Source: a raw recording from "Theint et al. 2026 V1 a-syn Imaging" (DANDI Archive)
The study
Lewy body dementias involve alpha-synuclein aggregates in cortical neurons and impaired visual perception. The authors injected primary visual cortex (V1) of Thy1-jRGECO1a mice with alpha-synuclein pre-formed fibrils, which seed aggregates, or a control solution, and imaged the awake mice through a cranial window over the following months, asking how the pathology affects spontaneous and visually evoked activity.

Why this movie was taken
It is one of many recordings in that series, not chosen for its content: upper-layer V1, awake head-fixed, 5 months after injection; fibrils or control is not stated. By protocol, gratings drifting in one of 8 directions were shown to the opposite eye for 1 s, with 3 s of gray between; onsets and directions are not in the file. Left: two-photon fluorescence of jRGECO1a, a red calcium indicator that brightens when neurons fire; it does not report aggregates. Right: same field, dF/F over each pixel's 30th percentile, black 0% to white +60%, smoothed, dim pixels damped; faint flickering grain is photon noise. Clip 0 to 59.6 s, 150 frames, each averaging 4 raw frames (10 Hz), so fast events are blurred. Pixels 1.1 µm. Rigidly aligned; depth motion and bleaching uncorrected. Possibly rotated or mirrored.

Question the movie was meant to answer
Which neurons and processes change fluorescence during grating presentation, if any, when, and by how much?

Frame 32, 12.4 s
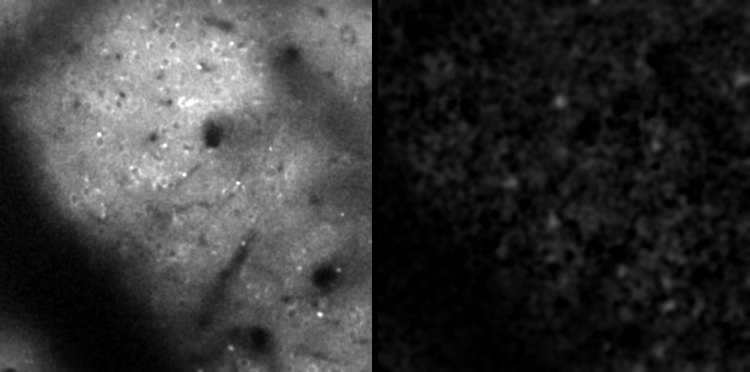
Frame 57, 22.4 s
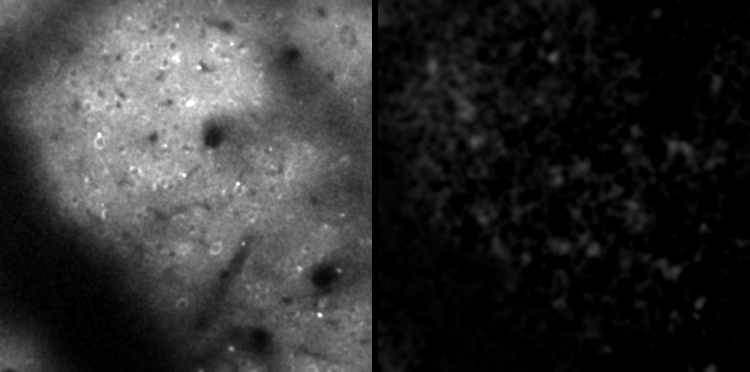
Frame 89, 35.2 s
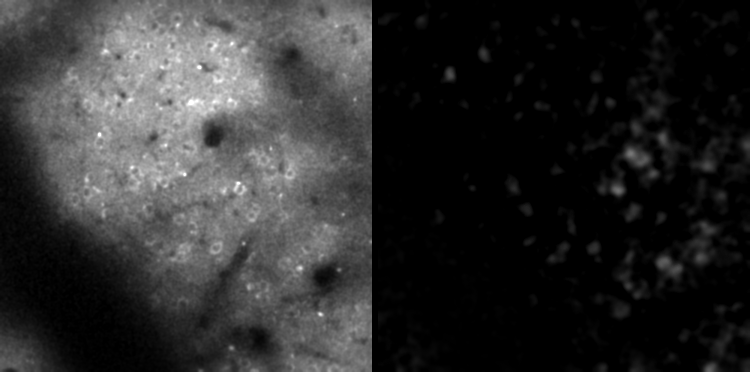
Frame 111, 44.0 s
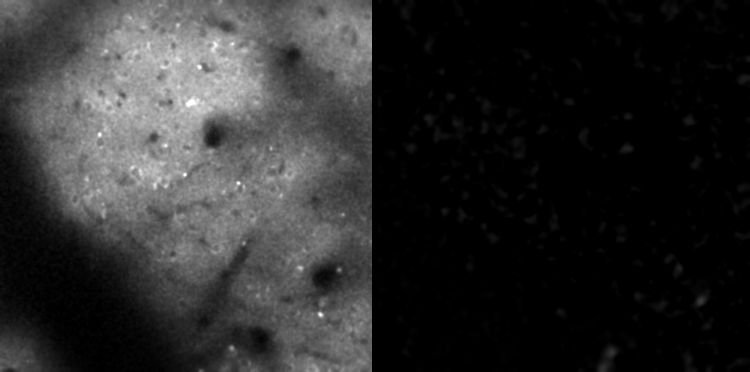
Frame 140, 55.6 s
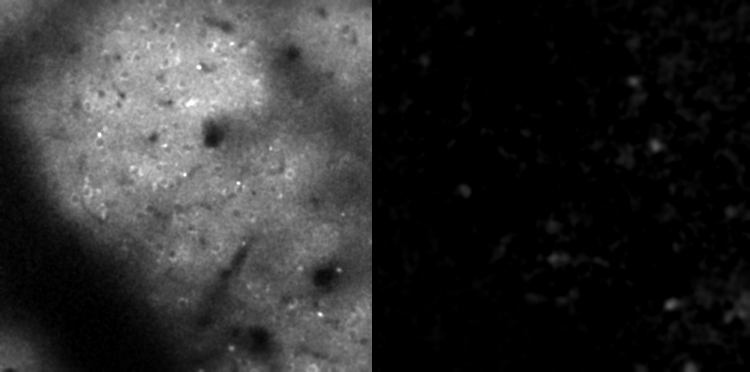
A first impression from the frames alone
Trials eight apart, presumably the same direction, give one of the strongest neuropil rises and then almost none. Seen: neuropil brightens across nearly the whole field from 13.6 to 14.4 s, while the 45.6 s frame has only diffuse weak grain and the kymograph shows no sharp band there. If direction order repeats every 32 s, both trials had the same stimulus. Inference: brain state, running, blinking or gaze gates the shared neuropil signal strongly, or the 13.6 s rise is largely an arousal or movement response. Tuned-cell identity and neuropil size would then be controlled separately. This matters for any comparison between treatment groups based on response amplitude.

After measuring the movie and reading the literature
Same grating, unequal brain glow: ordinary trial variability
Two showings of what is probably the same moving pattern gave a strong and then a small background brightening, but the second began from an already raised level and a gap this large is expected by chance among the seven available pairs; its cause is unknown.

The decisive tests of cause cannot be run: there is no stimulus log, pupil, eyelid, running or calcium-independent channel. Depth motion is uncorrected. What follows concerns 1 pair of 7 in one 60 s excerpt.

Upper-layer V1 brightens to gratings on a 4 s clock in 5 of 5 grating movies and 0 of 1 black-screen movies. The reader noticed a strong rise at 13.6 s and almost none eight trials later, assumed the same direction, and inferred gating by brain state.

The assumption about order gains support. The pattern of active cell-sized spots repeats at a lag of eight trials in 3 of 5 grating movies, including this one (+0.16, p<0.0002), and not in black screen; two grating movies showed no significant repeat. A fixed sequence is inferred, not logged. The focal pair is itself the exception: r=-0.18, against +0.07 to +0.41 in the other six. With absolute patterns one other pair also fails.

The brightness difference is partly real. The first response reaches +9.3%; the second peaks at +3.6% from a pre-stimulus level of +3.4%, the highest of 15 trials. 'Almost none' depends on the baseline: short pre-windows give about zero, but one reaching before the early rise gives +3.0 to +4.6%, mid-rank or lower among 15. The pair is the largest of seven differences, yet shuffled trials give one as large in 66% of shuffles. No grating movie shows an exceptional pair.

Several results went against easy explanations. Post-stimulus level does not add to pre-stimulus level (slope -0.14, CI -0.37 to 0.11), so I withdraw additive occlusion as a mechanism. The image is least stable before 45.6 s, but motion measures fail to predict gray-period brightness (R2 -0.28), leaving motion possible but unproven. A correlation of -0.89 between pre-level and response equals the black-screen value and is arithmetic. Light leak is at most a minor part.

Processing: the right panel clips at each pixel's 30th percentile and is not bleach-corrected, which enlarges the contrast between early and late trials (field mean 11.3 vs 3.3% at 14.0 and 46.0 s; 9.3 vs 3.6% detrended in the left panel). The 0.4 s averaging blurs onsets, and 60 of 150 s leaves seven pairs. These inflate the impression but do not create the clocked rise.

The claim that cell identity and neuropil size are controlled separately is not supported: here both fail. Shared, state-dependent neuropil variability in mouse V1 is known, as is shared spiking variability. The source paper could not be opened. I conclude ordinary variability plus selection and baseline choice (about 65%), cause untested.

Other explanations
1) State, eyelid or gaze gating changed this trial: about 17%. For: the tuned-cell pattern is missing too (r=-0.18; the other six pairs +0.07 to +0.41), and absolute level does not add to the pre-level. Against: no behavioural marker; disparity not exceptional. This overlaps with 'ordinary variability', which may itself come from state. 2) Movement or depth shift sets the difference: about 10%. For: poor image match before 45.6 s (lowest of 15 trials) and second-largest jump. Against: motion measures do not predict gray-period brightness (cross-validated R2 -0.28), and poorer image match does not go with weaker pattern repeats (r=-0.58 against match, n=7, the wrong sign). In-plane measures are weak for depth motion, so it is not excluded. 3) Different directions: about 6%. Against: lag 8 has the highest pattern correlation (+0.16; other lags -0.22 to +0.03). For: this pair does not match; but 45.6 s resembles no other trial clearly (best +0.20). 4) Bleaching (~9% per min): about 1%; difference 10.4-10.6% after linear or cubic detrending. 5) Screen light leak: about 1% as main cause; the rise grows with pixel brightness (5.6 raw units in darkest decile, 70.8 in brightest; intercept 5.9), so a uniform addition explains at most about a tenth at typical brightness.

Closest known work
Nearest, opened in part: PMC5519560 (Lee 2017). Same: neuropil in mouse V1 responds strongly to drifting gratings, and its trial-to-trial noise is coherent over at least 200 um and state-dependent. Differs: OGB/GCaMP6s, many trials, motion-filtered, and neuropil found more reliable than somata. Left as new: only one unequal pair with jRGECO1a, which is not exceptional. Also opened: PMC4534383 (Lin 2015), shared multiplicative and additive variability to gratings in cats and quietly awake mouse V1, spikes; PMC7728401, additive model of spontaneous and evoked calcium, which my main-movie slope does not support for this clip; PMC8643497, fibril-seeded cortex, no such trial-pair result in passages read. Abstract only: PMC6562203, state and motor modulation of V1; PMC7318612, z-motion artefacts.

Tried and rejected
Bleaching. Light leak as main cause. Additive occlusion, my first reading: contradicted by the flat post-versus-pre slope in the main movie and dropped. Motion as proven cause: regressors failed cross-validation; subtracting them anyway cuts the focal difference from 9.8 to 5.9% and makes another pair the largest (7.2%), so it is reported but not relied on. Pre-level correlation as gating (black screen gives the same). Amplitude repeating by direction: main r8=0.30, p=0.18; nominal only in rec_16235785 (p=0.02-0.04) and for one measure in rec_16235733 (p=0.042), uncorrected. Tuned cells preserved in the focal pair: no, top-15 responders at 13.6 s average -0.022 at 45.6 s against -0.002 in other trials, while 6 of 6 other pairs exceed other trials, some barely. With absolute rather than baseline-subtracted patterns, 5 of 7 pairs are positive, so the focal pair is then not alone in failing. Static puncta as focus marker: inconclusive.

